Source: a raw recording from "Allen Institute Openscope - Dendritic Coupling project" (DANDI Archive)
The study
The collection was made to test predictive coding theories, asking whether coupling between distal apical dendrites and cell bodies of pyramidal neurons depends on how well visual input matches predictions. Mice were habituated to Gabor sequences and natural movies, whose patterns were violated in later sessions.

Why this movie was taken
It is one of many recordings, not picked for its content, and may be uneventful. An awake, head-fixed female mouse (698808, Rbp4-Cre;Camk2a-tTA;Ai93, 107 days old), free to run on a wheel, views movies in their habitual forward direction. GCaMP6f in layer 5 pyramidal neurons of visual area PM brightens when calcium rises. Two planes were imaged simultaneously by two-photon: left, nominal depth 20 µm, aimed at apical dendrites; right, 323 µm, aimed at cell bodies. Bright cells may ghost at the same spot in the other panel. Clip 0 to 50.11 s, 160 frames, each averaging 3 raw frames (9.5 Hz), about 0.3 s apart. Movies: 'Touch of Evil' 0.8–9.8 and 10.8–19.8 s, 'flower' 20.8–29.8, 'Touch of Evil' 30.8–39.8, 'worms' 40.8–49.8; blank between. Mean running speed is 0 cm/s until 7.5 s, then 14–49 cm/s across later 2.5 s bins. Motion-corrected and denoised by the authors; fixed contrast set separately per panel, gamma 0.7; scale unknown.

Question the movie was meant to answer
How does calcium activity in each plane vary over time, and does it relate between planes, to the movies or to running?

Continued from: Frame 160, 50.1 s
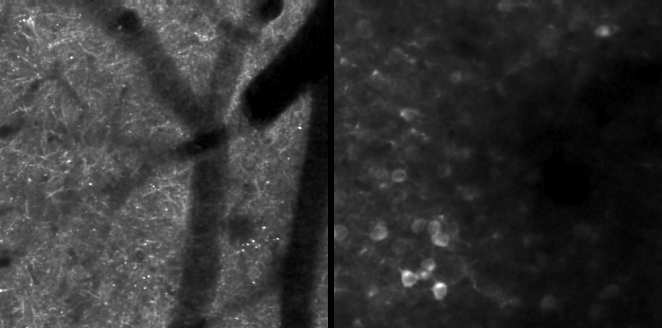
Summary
Layer 5 pyramidal neurons carry feedback-rich input on apical tufts and drive output from their somata. Back-propagating spikes and dendritic calcium spikes can link the two, and GCaMP6f reports the resulting calcium. Here, activity came in brief bursts passed among small, changing sets of neurons. After sparse early events at rest, tufts and three deep somata rose almost together at 7.9 s, around running onset. Larger tuft bursts followed at 11.7–12.3, 15.8–16.1, 17.6–18.0, 23.0–24.9, 31.8–32.5, 34.0–34.7, 36.6, 41.9–42.5, 45.1–45.4, 46.6 and 47.6 s, separated by quieter spells. Strongly active somata also lit basal dendrites, as at 12.3 and 36.6 s (two different cells), consistent with back-propagating spikes. Tufts usually returned toward baseline before somata, as expected from the slower somatic calcium kinetics reported in layer 5 (PMC6974354), though longer somatic firing could add to it. Some somata fired with no visible tuft partner (21.7, 38.1 s), and some tufts without a visible soma (13.6 s). By 50.1 s tufts were mostly quiet while two somata remained raised.

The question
Partly answered. Calcium in both planes varied as short, sparse bursts. Onsets in the two planes rose and fell together within one 0.3 s step (correlation about 0.67; time-shifted controls during running reached at most 0.33), but with different participants and durations. This supports related population activity; coupling within single neurons is unproven, because no trunk was traced. The film shaped what fired. During the second and third showings of 'Touch of Evil', both while running, the same sites were active at the same film points in both planes (pattern correlation about 0.29 for tufts and 0.40 for somata, against at most 0.10 at time shifts of 1.6 s or more). The first showing, mostly at rest, matched only weakly, and mainly in somata in its last two seconds, after running began. Running onset accompanied the 7.9 s burst, whose three somata did not refire at that film point later. Across later bins, activity did not rise with running speed. One start of running cannot show whether running or arousal gates the film response; in other work, acetylcholine signals a locomotion state and boosts layer 5 responses (PMC11281783). Prediction cannot be tested, since no pattern was violated.

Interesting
First, one lower-group soma flared 8.0–8.3 s into all three 'Touch of Evil' showings (8.8, 18.9, 39.1 s), and the central neuron about a second into the second and third (11.7–12.3, 31.8–32.1 s). Selectivity for a scene is the simplest reading. I am confident of the repeats, less of the cause; many shuffled repeats with running and pupil measured could test it. Its touching neighbour fired at other times, so adjacent cells need not share drive.

Second, two tuft–soma pairs recurred. A star of tuft branches and a diffuse deep cell lit together at 23.0–23.3, 42.9 and 46.3–46.6 s, and a thick tuft branch low beside the central vessel lit with a soma beneath the dim region at 36.6 and 47.6 s. Each pair recurred across different films, so a shared scene is an unlikely explanation. Each could be one neuron. Confidence is moderate; sparse labelling, a structural z-stack and faster imaging could trace the link and order.

Third, a cluster of puncta right of the central vessel brightened near 40.5 s, faded, and brightened again from 49.2 s, around the end of two films, with little branch activity. They could be spines receiving clustered input, axonal boutons or dendrites in cross-section. I am confident they recurred, not of their identity; high-magnification imaging with a structural marker and glutamate sensor could distinguish these.

